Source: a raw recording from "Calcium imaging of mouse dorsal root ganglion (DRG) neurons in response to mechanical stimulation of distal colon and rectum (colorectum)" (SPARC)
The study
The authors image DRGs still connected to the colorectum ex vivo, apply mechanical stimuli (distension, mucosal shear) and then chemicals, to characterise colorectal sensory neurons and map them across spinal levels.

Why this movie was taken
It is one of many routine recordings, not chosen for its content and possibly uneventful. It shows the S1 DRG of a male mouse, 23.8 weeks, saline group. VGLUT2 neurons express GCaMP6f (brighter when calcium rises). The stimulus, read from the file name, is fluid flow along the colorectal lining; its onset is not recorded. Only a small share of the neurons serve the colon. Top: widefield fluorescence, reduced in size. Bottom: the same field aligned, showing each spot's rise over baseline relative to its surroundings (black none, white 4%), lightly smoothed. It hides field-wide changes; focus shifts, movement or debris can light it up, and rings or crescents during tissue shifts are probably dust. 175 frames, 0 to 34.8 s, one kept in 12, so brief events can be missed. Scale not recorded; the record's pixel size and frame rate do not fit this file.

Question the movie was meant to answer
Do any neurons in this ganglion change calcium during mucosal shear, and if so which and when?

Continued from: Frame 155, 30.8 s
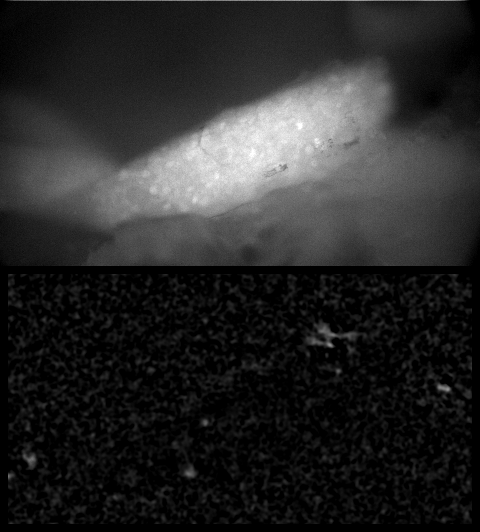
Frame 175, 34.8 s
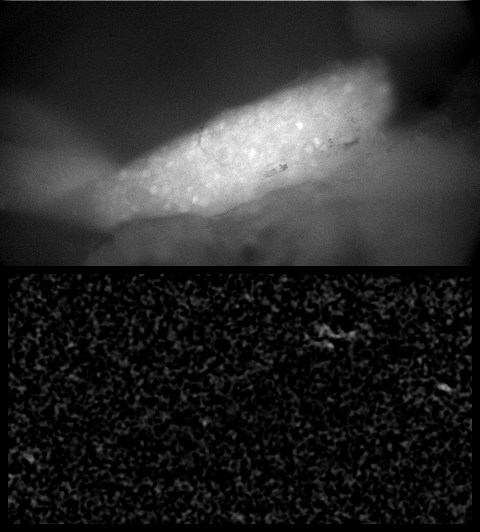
The second mid-ganglion candidate goes silent and then has one more bout, repeating the on-off pattern expected of an intermittently firing VGLUT2 neuron. Its spot is lost in the flicker by about 31.8 s, returns in the same place by 33.4 s, is brightest near 33.8 to 34.0 s at about 5%, and is declining by 34.8 s. Spikes adding calcium faster than the soma clears it, then slowing, could do this. The last step is uncertain, because the final frame of the map is noisier overall.

The ganglion does not move while this spot rises, so tissue shift is not the cause. The lower-margin site decays from 31.2 s and is lost by 32.0 s, completing a single small rise and fall that may be a neuron. The weak rise in the small cell toward the blunt end also fades by 32.0 s.

The recording ends with no shared response. This recurrent site fires after the slip near 27 s that may mark the end of flow, which looks more like ongoing activity or after-discharge than a direct shear response, but without a recorded onset neither can be confirmed.

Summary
Spikes from a peripheral ending can invade a DRG soma and open calcium channels, so GCaMP6f brightens in VGLUT2 neurons, then dims as the soma clears calcium. Most somata here stayed at baseline, but at least seven fixed, compact sites rose by about 4 to 13% and fell over about a second, more than the tissue's small slips could produce.

They are the first mid-ganglion site (5.2–10 s) and its weak neighbour (2.6, 8.5 and 13.4 s); a second mid-ganglion site (12.6–22, 28.2–31 and 33.2 s to the end); a lower-flank cell (weak before 5 s, strongest 7–12 s, again 21–24 s); a third candidate near the debris (9.6–12, 13.8–14.6, 15.4–18 and 20.4–22 s); a cell near the brightest soma (18.6–25 s, peak 21.4 s); and a small cell toward the blunt end (1.4, 19.8, 21.6, 24 and 26 s, weakly 31 s). A lower-margin site rose once, at 30–32 s.

The border patch followed tissue position. The ganglion stepped at 5.0–5.6 s and slipped back from 27.0 s.

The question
Yes, several neurons probably changed calcium, but the movie alone does not tie them to shear. Another shear recording of this ganglion shows the same step and return, also about 22 s apart, and distension recordings do not, so flow may have run from 5 to 27 s. One shear recording of another ganglion lacked clear steps, so this stays an inference.

If it is right, the lower-flank cell is the best shear candidate: its main activity began about 1.5 s after the step here and about 1 s after it in the other recording. The first mid-ganglion site began with the step. The second mid-ganglion site, the third candidate and the cell near the brightest soma began within that window, but 4 to 13 s after the step. The small blunt-end cell and the weak neighbour fired before it, so at least part of their activity is ongoing. No group rose together, and weak or out-of-focus responses could be missed.

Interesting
1. The lower-flank cell also rose by 15% and about 35% late in two probable distension recordings. It may be a colorectal afferent sensitive to both stimuli, a class not found among S1 neurons in earlier work (PMC6513768). Confidence in a neuron is high, in the class low. Repeated timed flow and pressure steps would test it.

2. The second mid-ganglion site, the third candidate and the cell near the brightest soma were silent during distension in a closely matched focal plane. That fits mucosal afferents, about a fifth of S1 colorectal neurons in that work, but they were also silent in the second shear recording, which looks to be at a different focus. Confidence is low. Repeating flow at one focus, then blocking the nerve, would decide.

3. Neighbouring sites took turns, such as the blunt-end cell and third candidate near 20.5 s. Confidence in separate cells is high; whether the turns reflect separate receptive fields or chance is unknown. Full-rate imaging with and without flow could tell.

